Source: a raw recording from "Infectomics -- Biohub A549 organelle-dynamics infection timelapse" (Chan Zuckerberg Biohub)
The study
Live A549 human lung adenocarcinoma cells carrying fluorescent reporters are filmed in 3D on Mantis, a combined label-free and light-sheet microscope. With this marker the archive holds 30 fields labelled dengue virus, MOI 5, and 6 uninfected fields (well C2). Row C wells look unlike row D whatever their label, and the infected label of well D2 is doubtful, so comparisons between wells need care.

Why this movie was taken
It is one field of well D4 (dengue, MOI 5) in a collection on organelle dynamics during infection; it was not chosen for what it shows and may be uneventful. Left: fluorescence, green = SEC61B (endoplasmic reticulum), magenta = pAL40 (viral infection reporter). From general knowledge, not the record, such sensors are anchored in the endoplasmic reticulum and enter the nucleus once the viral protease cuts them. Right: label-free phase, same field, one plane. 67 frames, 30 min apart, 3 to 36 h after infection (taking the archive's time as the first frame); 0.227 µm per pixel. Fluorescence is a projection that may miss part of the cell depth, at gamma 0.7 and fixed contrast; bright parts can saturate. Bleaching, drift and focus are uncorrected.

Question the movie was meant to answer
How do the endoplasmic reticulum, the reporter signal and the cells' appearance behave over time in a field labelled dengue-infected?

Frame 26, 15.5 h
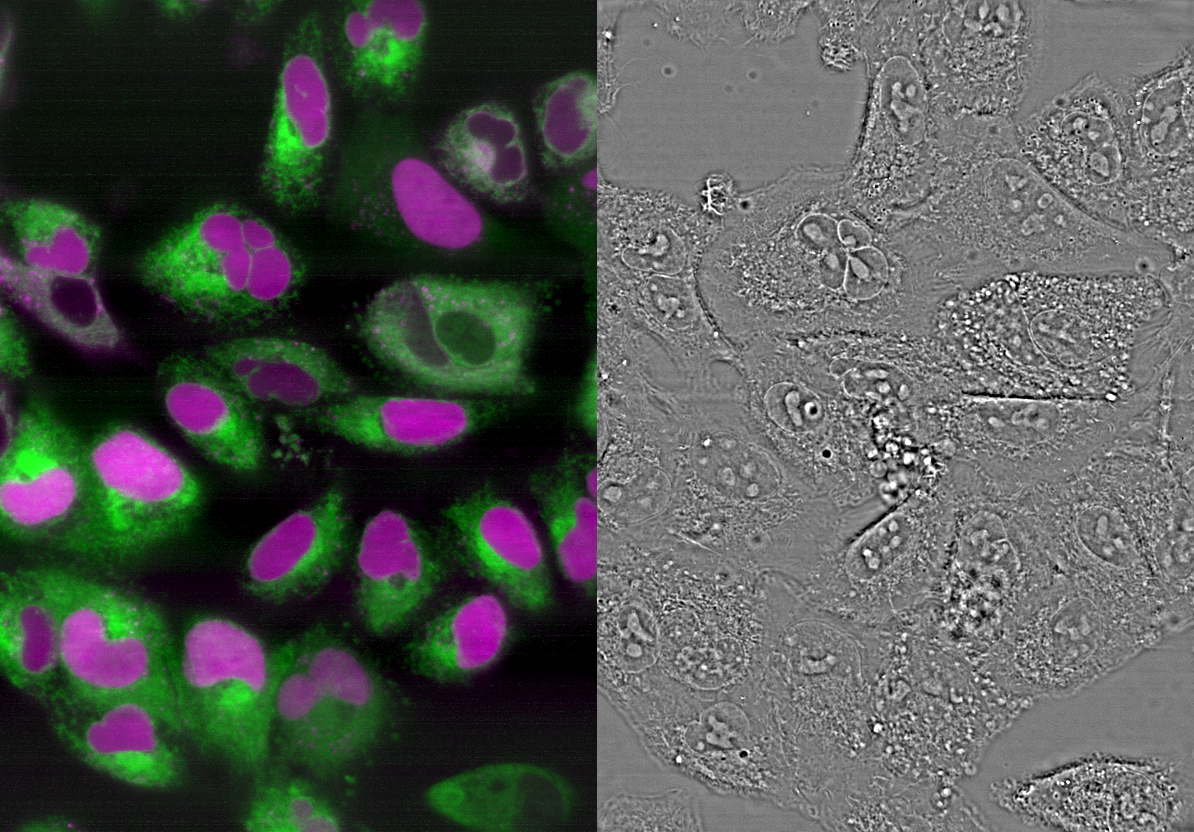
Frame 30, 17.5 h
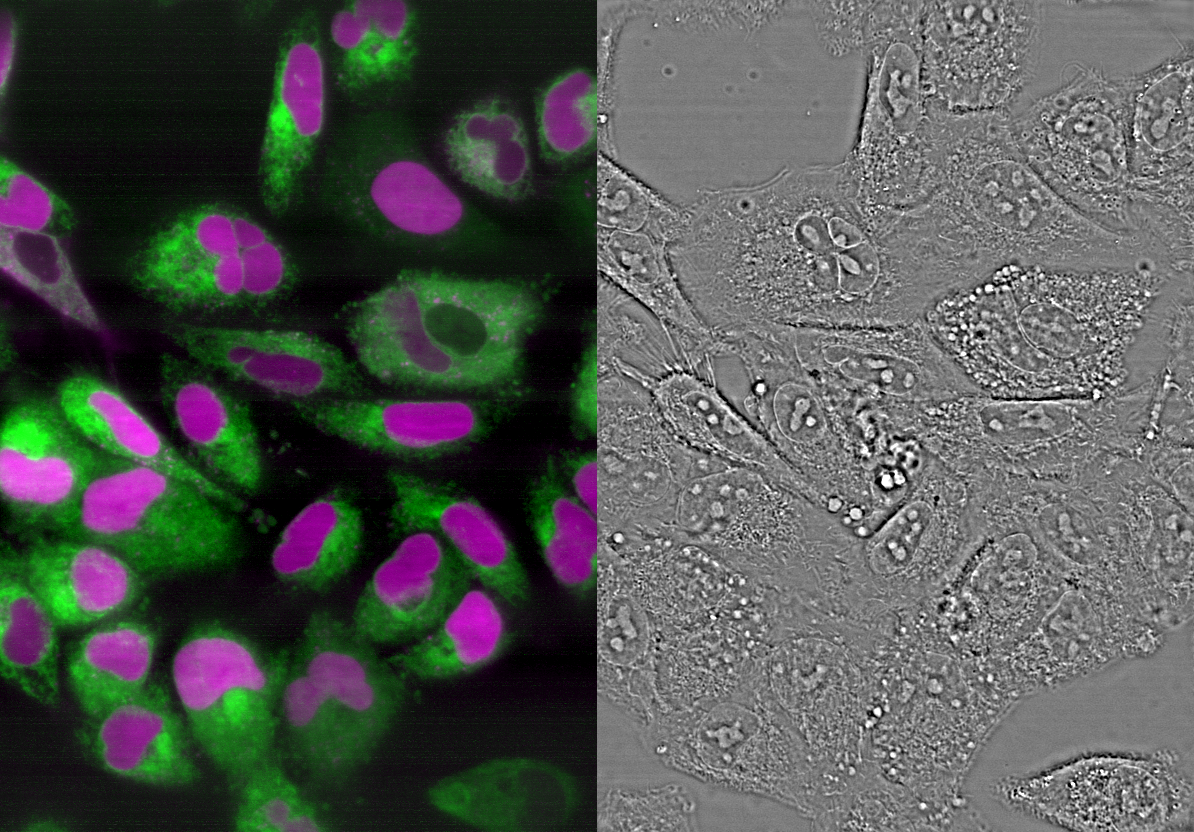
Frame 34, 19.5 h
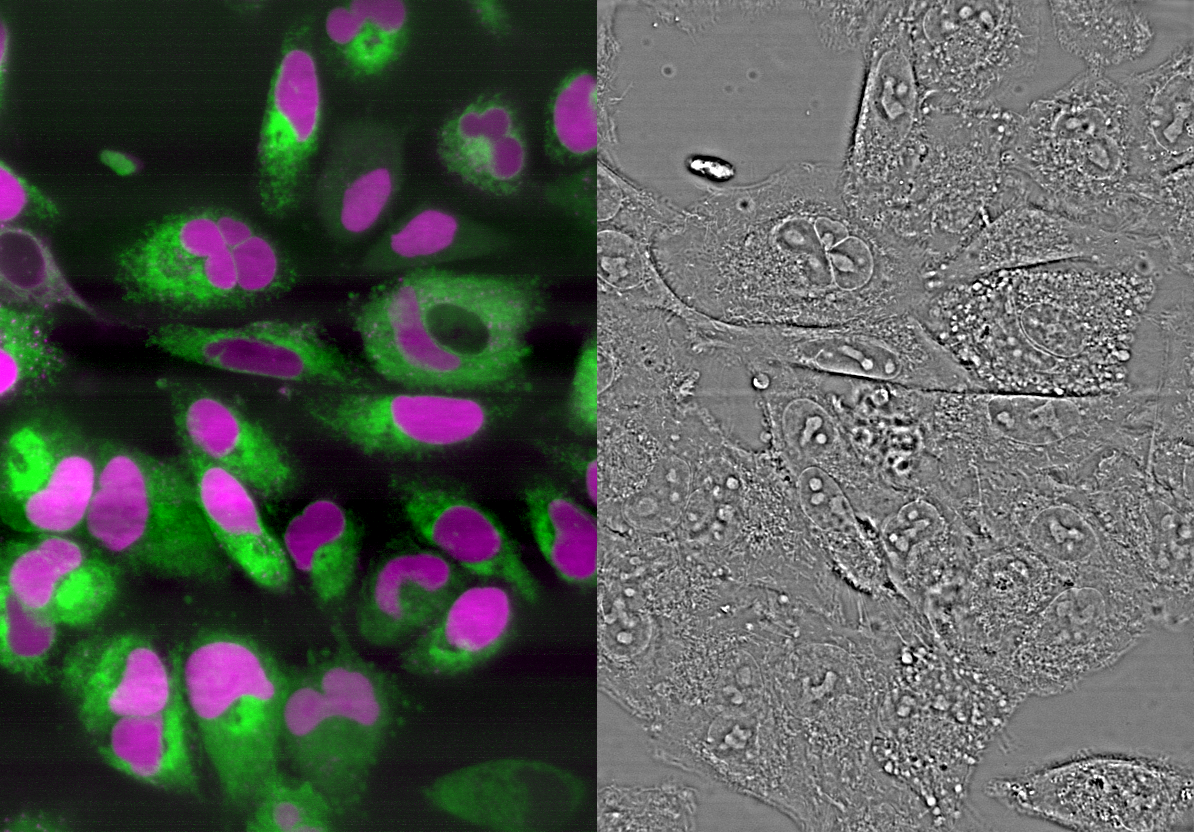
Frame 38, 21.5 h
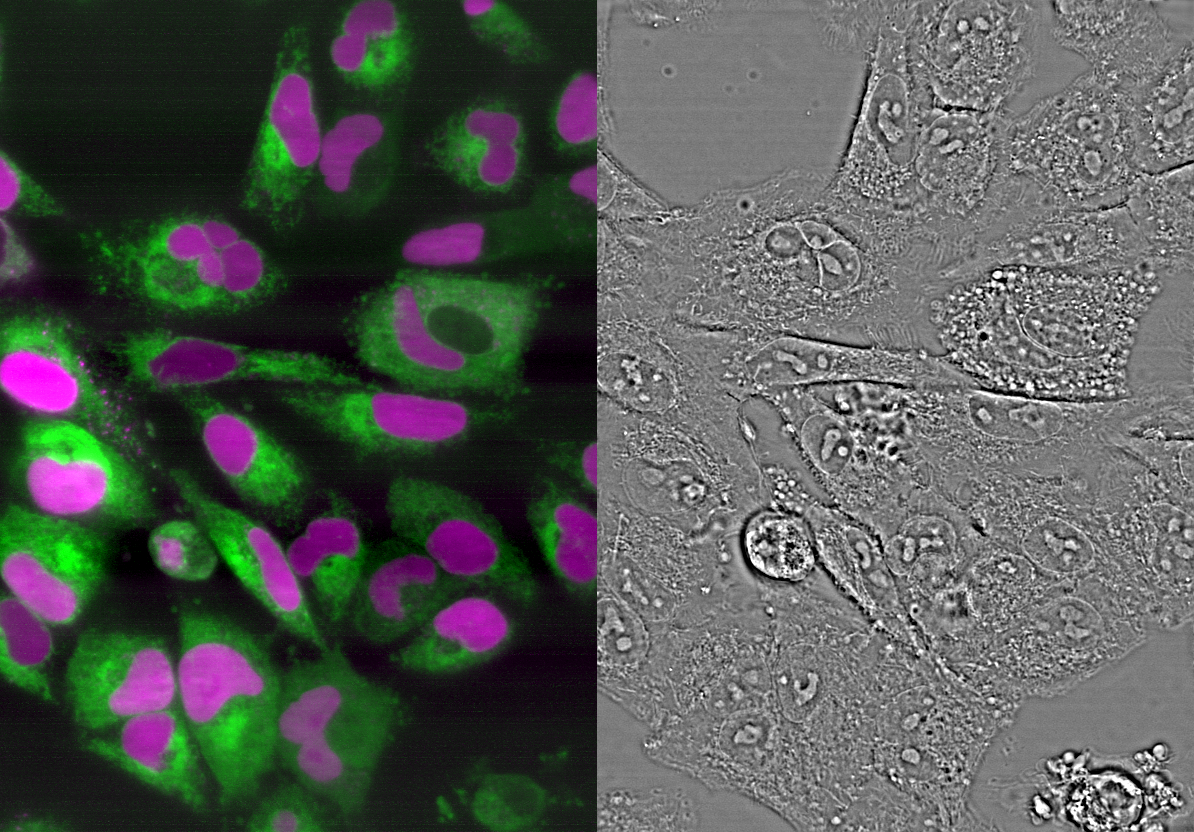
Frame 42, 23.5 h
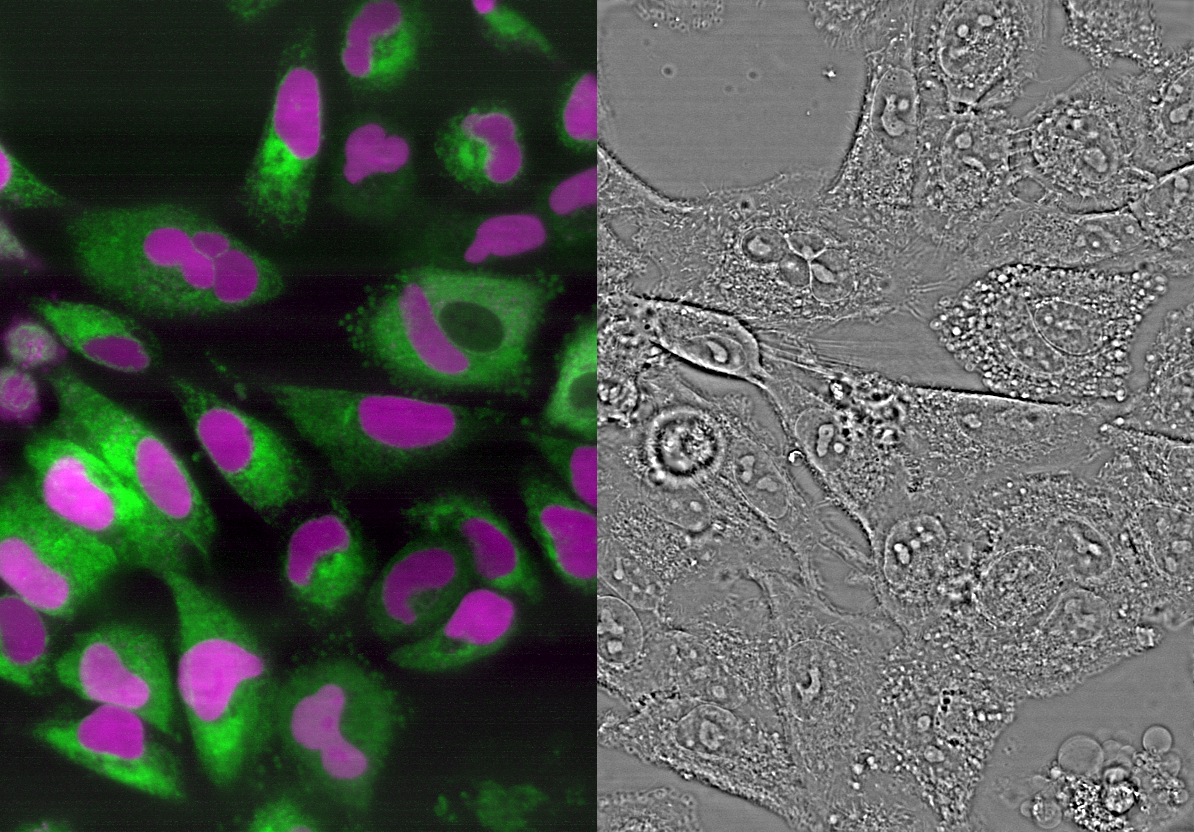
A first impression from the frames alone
ER condenses into a ball or ring seated in a nuclear notch, repeatedly and in separate cells. Seen: SEC61B becomes a dense juxtanuclear mass from about 15 h. In several cells it has a darker core or ring form and the nucleus bends around it into a kidney, C or heart shape. It persists for hours and moves with the bright crawler. Known: flaviviruses gather ER into perinuclear replication compartments. Inference: these rings may be such compartments, and their dark core may hold the centrosome, Golgi or replication membranes. Indented nuclei already exist at 3 h, so the notch alone is not evidence.

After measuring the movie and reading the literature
Infected cells gather their ER beside the nucleus
In two of two wells where the dengue sensor entered the nuclei, the endoplasmic reticulum gathered into a dense mass beside the nucleus in roughly half to four fifths of the cells measured, resembling the flavivirus "viroplasm" already described in fixed cells, but the movie carries no marker that proves it.

First, what is missing. No viral, Golgi or centrosome marker is present, the only uninfected movie opened is nearly empty, and there is one field per well. Ring frequency could not be compared: an automatic search found as many dark spots in D2 (97) as in D4 (60) or D3 (91), mostly holes in the ER mesh. So viral cause, the content of the rings and any push on the nucleus are untested.

What is seen is a change in ER layout. At frame 8 D4 cells carry a fairly even SEC61B network; by frame 28 most have one dense mass beside the nucleus. With a narrow zone around each nucleus, 13 of 17 D4 cells and 10 of 15 reporter-positive D3 cells exceed a condensation ratio of 2 at frame 28, against 2 of 18 in D2, which is labelled dengue but shows no nuclear sensor. The difference holds at frame 42; at frame 56 it holds for D4 but not D3 (p=0.08). An index without cell picking agrees. C4, also with little nuclear sensor, stays low until a weak late rise.

Timing is mixed. In D4, cells with nuclear sensor are no more condensed than the others at frames 14-18, but are at frames 24-26 (2.35 v 1.83; 2.43 v 1.84), which fits a lag of hours. D3 shows no such link, one frame goes the other way, and its cells without visible sensor are condensed too. Those may be infected cells lacking the sensor, or a well effect.

Clear rings are few: two cells in D4 and two in D3 have a closed wall 1.3-1.8 times brighter than the core. One lasts about 6 h; one alternates with a solid ball. The left-edge cell has an open horseshoe and the crawler a patchy mass.

The notch claim is weakest. The ER peak faces the main hollow in 14 of 23 notched D4 nuclei but 8 of 19 in D3, and in both cells followed the cleft came before the sensor moved. The hollow probably marks the cell centre.

Could the images produce this? Saturation is about 0.1-0.2% at the later frames checked and uniform bleaching does not raise a within-cell ratio. Projection of a thicker centre could inflate it; thickness was not measured. A dark core is not expected from thickness.

The reading follows published work: toroidal viroplasm with bean nucleus in Zika and dengue 2 (PMC8699624), converging perinuclear ER compartments (PMC10754076), MTOC clustering in A549 (PMC13288479), and a dengue sensor rising with perinuclear ER signal (PMC9640912). What is left is a live case in A549. Next: stain dsRNA, NS4B and pericentrin after filming, with a populated uninfected control.

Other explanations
(a) Well, density or treatment difference unrelated to virus: fits D3/D4 v D2 and the condensed reporter-negative D3 cells; fits less well the link with reporter state inside D4 at frames 24-26. About 12%.
(b) Ordinary cell-centre ER with a constitutional notch: explains clefts before reporter entry and D2 notches, not the rise of the mass. About 8% for the mass, but the likeliest account of the notch.
(c) ER stress or aggresome without replication compartments, including SEC61B overexpression: about 10%; overlaps with the virus route reported in A549 (PMC13288479).
(d) Projection: a cell thicker at the centre gives a brighter centre. The C and upper middle cells look spread in phase, but thickness was not measured. Alone about 5%; it may inflate the ratios.
(e) Small rings as mesh holes or vacuoles: a check shows such holes are common in all wells. Unlikely for the four profiled rings with a dense thick wall, quite possible for any other "ring".

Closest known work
Nearest: PMC8699624 (opened, passages). ZIKV in SNB19 cells: ER condenses into one toroidal (60%) or spherical (19%) viroplasm beside the nucleus by 24 h, nucleus typically concave and bean-shaped next to it, dsRNA close to the core, centrosome at the core; DENV-2 forms similar toroids, mature at 48 h (Fig. 1 caption suggests it shows this). Same: ball or ring, dark centre, hollow nucleus. Differs: these ER findings come mainly from fixed, stained astrocytoma cells; here live A549 with SEC61B and a sensor, without viral stain, and clear rings at about 15-21 h by archive time.
PMC10754076 (opened, passages): live ZIKV-infected HeLa, ER clusters converge into 50-300 um2 perinuclear compartments from 16 h; DENV in supplement. Same process; passages read do not discuss a notch.
PMC13288479 (opened, passages): WNV and ZIKV in A549, replication vesicles and ER cluster at the MTOC in a vimentin cage.
PMC9640912 (opened, passages): live DENV in U2OS with protease reporter; reporter moves from about 8 h and correlates with perinuclear ER signal. No ring or notch in passages read.
PMC7708840 (abstract only): ZIKV dense tubular matrix in central ER.
Left as new: live SEC61B plus sensor timing in A549 labelled dengue, and clefts that precede reporter entry in two cells.

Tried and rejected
Automatic nuclei worked in D4/D3 but missed most D2 nuclei, so wells were compared with hand-seeded, unblinded cells; some nuclear masks fell back to a circle. A first seed-free index failed (foreground jumped to 0.9 in D2) and was replaced. Notch/rim ratios and solidity from green-only masks were unreliable. Several ring profiles (D4 frames 34, 35, 43, 60) had misplaced centres or no closed wall. The automatic ring search was unspecific and gave no well difference. The field-level nuclear-reporter area also counts bright magenta cytoplasm (D3 already 27% at frame 4), so it was replaced by the per-cell test in a check, which corrected my earlier statement that condensation rises at the same time as reporter entry.

